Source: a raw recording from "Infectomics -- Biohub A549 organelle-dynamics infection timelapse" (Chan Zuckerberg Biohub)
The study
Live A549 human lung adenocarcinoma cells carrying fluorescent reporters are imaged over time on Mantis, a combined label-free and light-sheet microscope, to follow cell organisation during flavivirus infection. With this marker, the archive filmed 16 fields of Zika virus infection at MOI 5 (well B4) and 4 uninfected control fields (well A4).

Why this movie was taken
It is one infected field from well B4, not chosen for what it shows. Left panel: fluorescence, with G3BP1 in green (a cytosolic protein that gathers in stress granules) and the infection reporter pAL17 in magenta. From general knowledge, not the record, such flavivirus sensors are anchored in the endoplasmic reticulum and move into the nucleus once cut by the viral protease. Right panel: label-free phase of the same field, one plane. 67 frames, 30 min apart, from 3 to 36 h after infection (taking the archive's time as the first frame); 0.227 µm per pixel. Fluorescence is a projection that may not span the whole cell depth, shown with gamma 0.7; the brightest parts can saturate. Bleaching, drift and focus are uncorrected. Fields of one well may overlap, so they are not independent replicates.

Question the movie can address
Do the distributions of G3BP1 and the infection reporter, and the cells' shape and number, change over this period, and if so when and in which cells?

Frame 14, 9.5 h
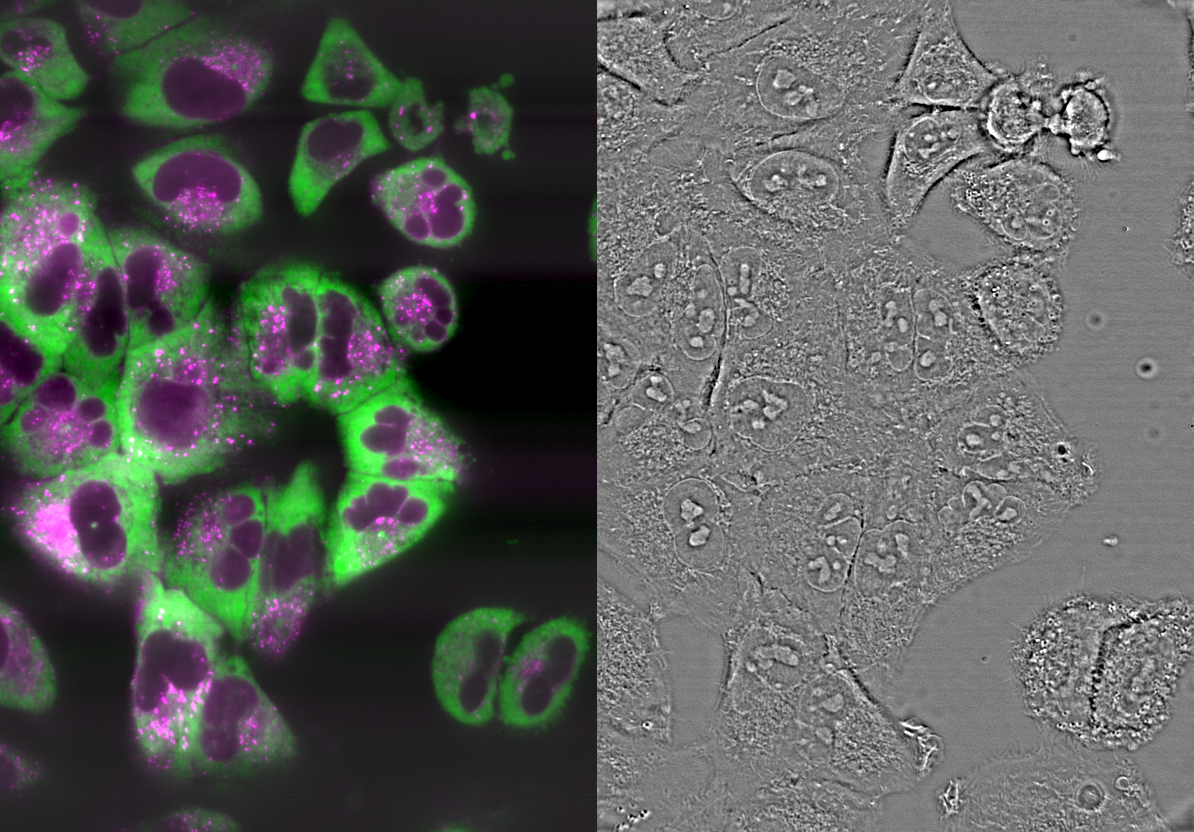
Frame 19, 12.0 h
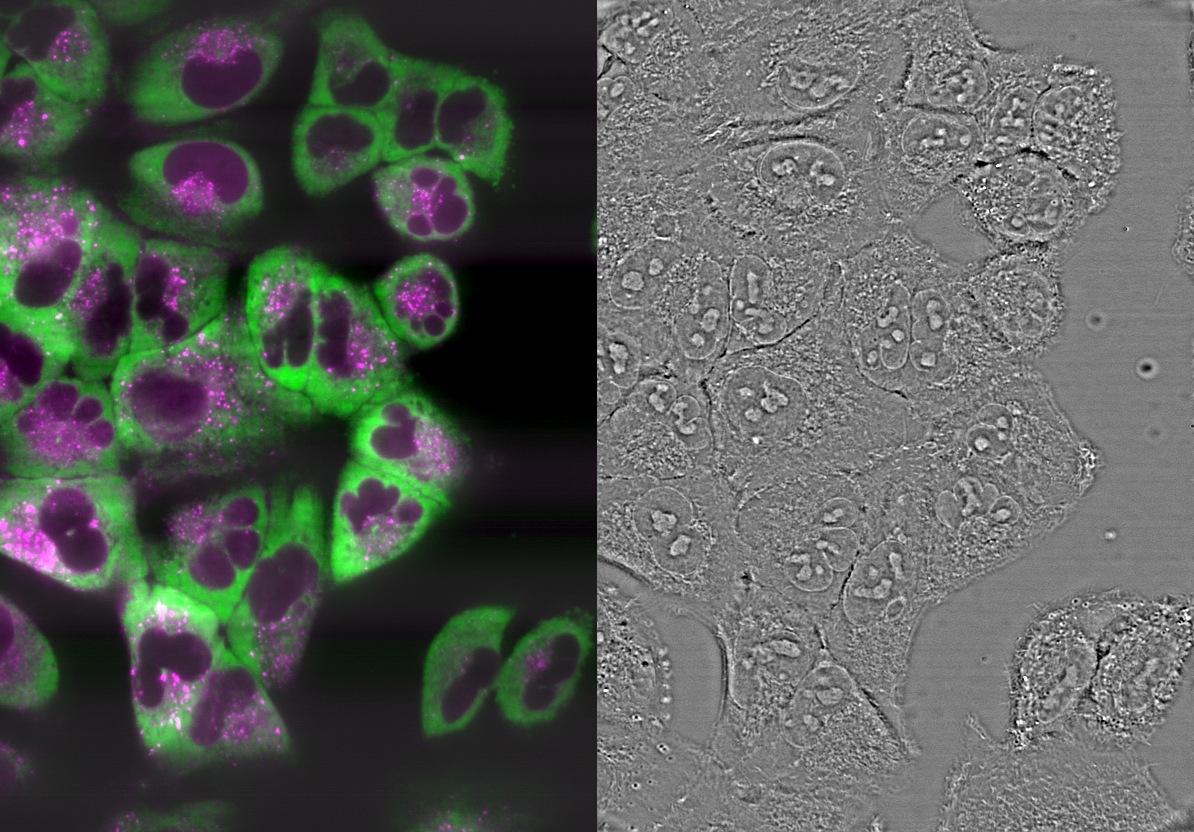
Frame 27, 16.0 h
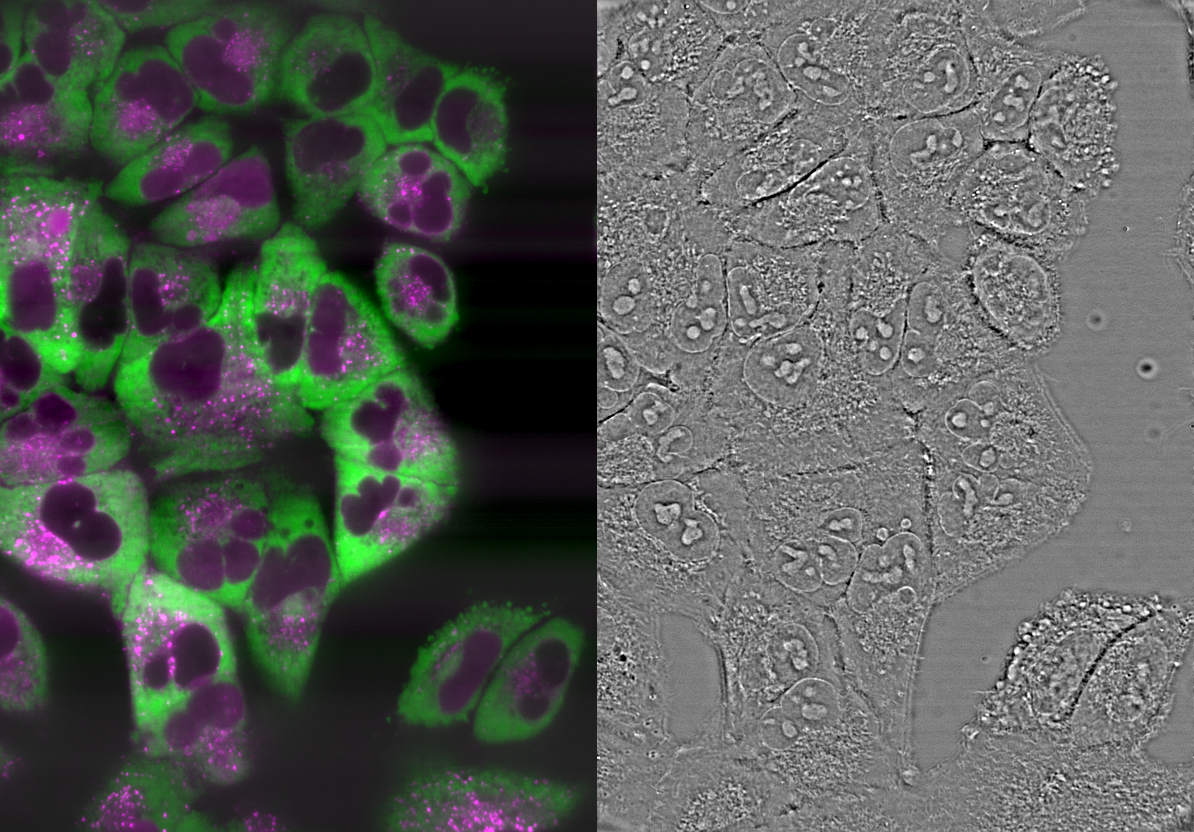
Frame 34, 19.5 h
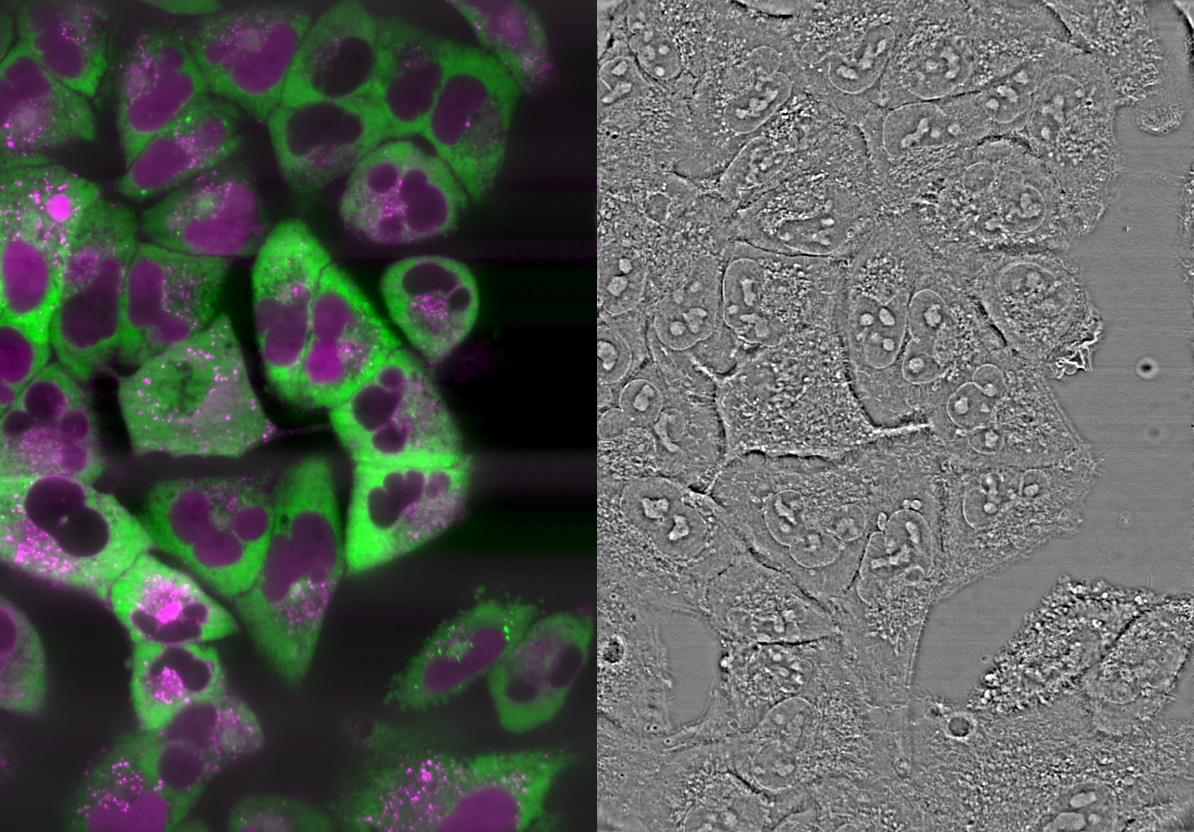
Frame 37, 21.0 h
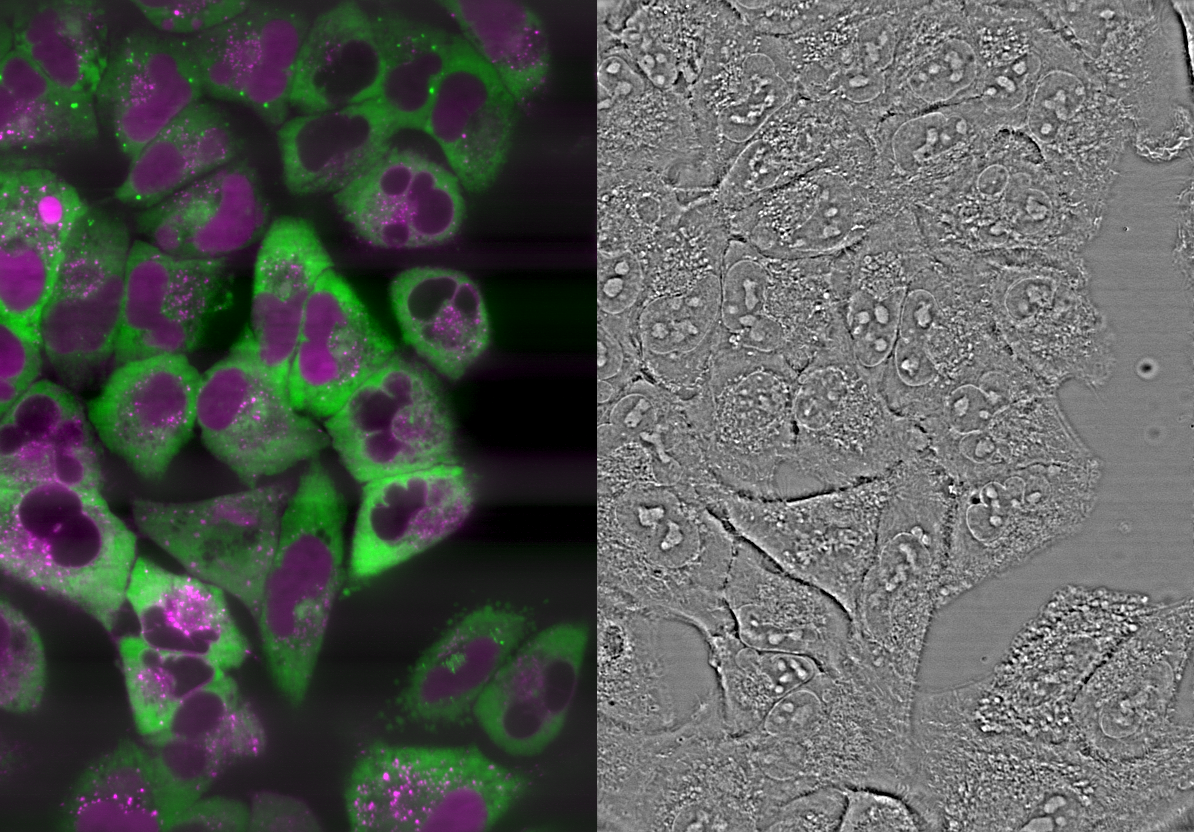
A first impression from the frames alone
A small nucleus-like body concentrates reporter far more than the nucleus beside it. Seen: a smooth round body beside the main nucleus is already visible at about 9.5-13 h at roughly nuclear brightness. It brightens from about 16 h, when nuclear filling begins elsewhere, and is far brighter than the main nucleus by 18-20 h. It persists to the end, becoming narrower from about 29 h as a G3BP1 cluster develops nearby. A separate dark round space appears between it and the nucleus at about 22.5-24.5 h. Inference: the early smooth, lobe-like appearance makes a micronucleus or a separated nuclear lobe plausible. Such a body might over-accumulate a nuclear-targeted fragment if import and retention differ from the main nucleus. A reporter inclusion or enlarged lysosome is the main alternative. If it is a micronucleus, it would be an unusually early and sensitive cleavage site readout.

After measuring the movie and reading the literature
Tiny nucleus-like body brighter than main nucleus
In one Zika-infected cell, a small round body that looks like an extra mini-nucleus gained about two to four times more infection-sensor signal than the main nucleus beside it, over the same hours; it was the only such case in the four infected fields examined.

This is one body in one cell, and its identity is untested: no DNA, lamin or lysosome marker is shown. The excess did not appear in the other three infected fields opened or the two uninfected ones.

What is seen: beside its large nucleus, the upper-left infected cell carries a round body about 5.9 µm across. It excludes G3BP1 from the first hours and in phase has a smooth interior, a bright rim and often a single dot. At frames 14 and 18 a faint reporter rim outlines it. Between 14 and 19 h its linearised reporter doubles (0.44 to 0.88), while the main nucleus rises from 0.115 to 0.28; the regression slope is 2.4. Both double over baseline at 19 h. After 20 h the body often clips, so its later ratios are lower bounds at those frames. A second G3BP1-excluding space in the same cell stays reporter-dark. 

What speaks against a simple story: before filling, the body was already about 3.3 times the nucleus and level with or slightly above its surroundings. The ratio did not grow during filling, and the nucleus had the larger fold rise (2.7 against 2.3). Overlying ER in a projection could supply the early signal, but so could a reporter inclusion. An apparent lead of the body over the nucleus depended on threshold and fit window and is withdrawn.

I favour a micronucleus or detached lobe that imports the cleaved fragment (about 70%), because of its rim, early G3BP1 exclusion and filling in step with its own nucleus. An inclusion or lysosome is the main rival (about 25%); typical reporter blobs exclude G3BP1 less and are irregular. Projection or display cannot easily create the rise, since surrounding signal falls meanwhile, but it affects the ratio's size.

The cause of the excess is unknown. Envelope per volume predicts roughly 2.3-fold, yet a separate small nuclear body in another field reached only about 0.83 of its nucleus, and no other automatically detected small object with a measured neighbour exceeded 1.3, in a search that was not exhaustive.

No paper accompanies the data. The nearest paper opened, PMC8605325, shows that intact micronuclei import an NLS reporter; PMC8080619 describes import defects; PMC8035210 shows unequal p21 accumulation across nuclear compartments. The flavivirus sensor papers do not mention micronuclei in the passages returned. Only the 2-4 fold excess is left as new, in a single case. The archive's virtual nucleus channel, raw depth-resolved intensities and an endpoint DNA/lamin B/LAMP1 stain would decide it.

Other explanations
1. Reporter-filled inclusion, enlarged lysosome or ER-derived body: about 25%. For: reporter at or above surroundings before filling; ratio to the nucleus constant from before filling; bright reporter blobs exist early in infected and uninfected cells. Against: most of those blobs exclude G3BP1 less (in/out mostly 0.7-1.5, a few control blobs 0.5-0.7, body 0.3-0.5), are clusters or puncta, and none was seen to fill with its nucleus.
2. Projection, gamma, clipping or bleaching: about 3% for the rise itself. Surrounding haze falls from 0.25 to 0.13 as the body rises, the edge is sharp and linearisation keeps the excess. Projection can explain much of the pre-15 h brightness, and single-cell ratios depend on unknown depth.
3. Engulfed or dying fragment: about 2%. Against: present 33 h in an intact host cell.
4. 'Earlier, more sensitive cleavage readout': not supported. The apparent 0.5-1.5 h lead depends on the threshold and fit window.

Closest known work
Nearest opened: PMC8605325 (passages): GFP-NLS marks intact micronuclei and almost all can import; size correlates with pore density and lamin B1. Same: a micronucleus takes an NLS reporter. Differs: no infection, and no excess over the nucleus in the passages read. What is left as new is only the 2-4x excess of a protease-released reporter, in one body.
PMC8035210 (opened, passages): p21-GFP accumulates at different rates across compartments of multinucleated cells. Closest to unequal filling; differs in protein, cause and compartment.
PMC9640912 (opened, passages): FlavER ER-anchored NLS sensor, live DENV, nuclear filling from about 8 h; the passages returned do not mention micronuclei.
PMC12336820 (opened, passages): same sensor family; the passages returned do not mention micronuclei.
PMC8080619 (opened, passages): review; pore-assembly and import defects, the opposite direction.
PMC7354628 (abstract only): ZIKV alters TPR, Nup153 and Nup98, with evidence that NS2B3 cleaves Nups. Not tested here.

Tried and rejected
- Early lead: tested with four thresholds and six breakpoint fits; depends on the window, withdrawn.
- Growing body/nucleus ratio: not found.
- Search for small filled G3BP1-negative objects, 4 infected movies x 8 frames (87 detections): the body scored 2.05; no other detection with a measurable neighbour exceeded 1.3, but most were nuclear lobes or edge fragments by eye. The limits missed the body itself at several frames, so the count is not exhaustive.
- Search for bright round bodies in 6 movies: otherwise puncta clusters, whole nuclei or cut nuclei.
- G3BP1-hole search before filling and in controls: control median red in/out 0.81 and 0.90, but 75th percentile 1.0 and top values 1.6-2.3, with gaps and edge cells included. The body's pre-fill value is thus within the control range and discriminates poorly.
- Surface-to-volume law: too few separate bodies to fit.
- Kinetics after 20 h: not interpreted because of clipping.
- Not possible here: DNA, lamin, lysosome stains; depth-resolved intensity.

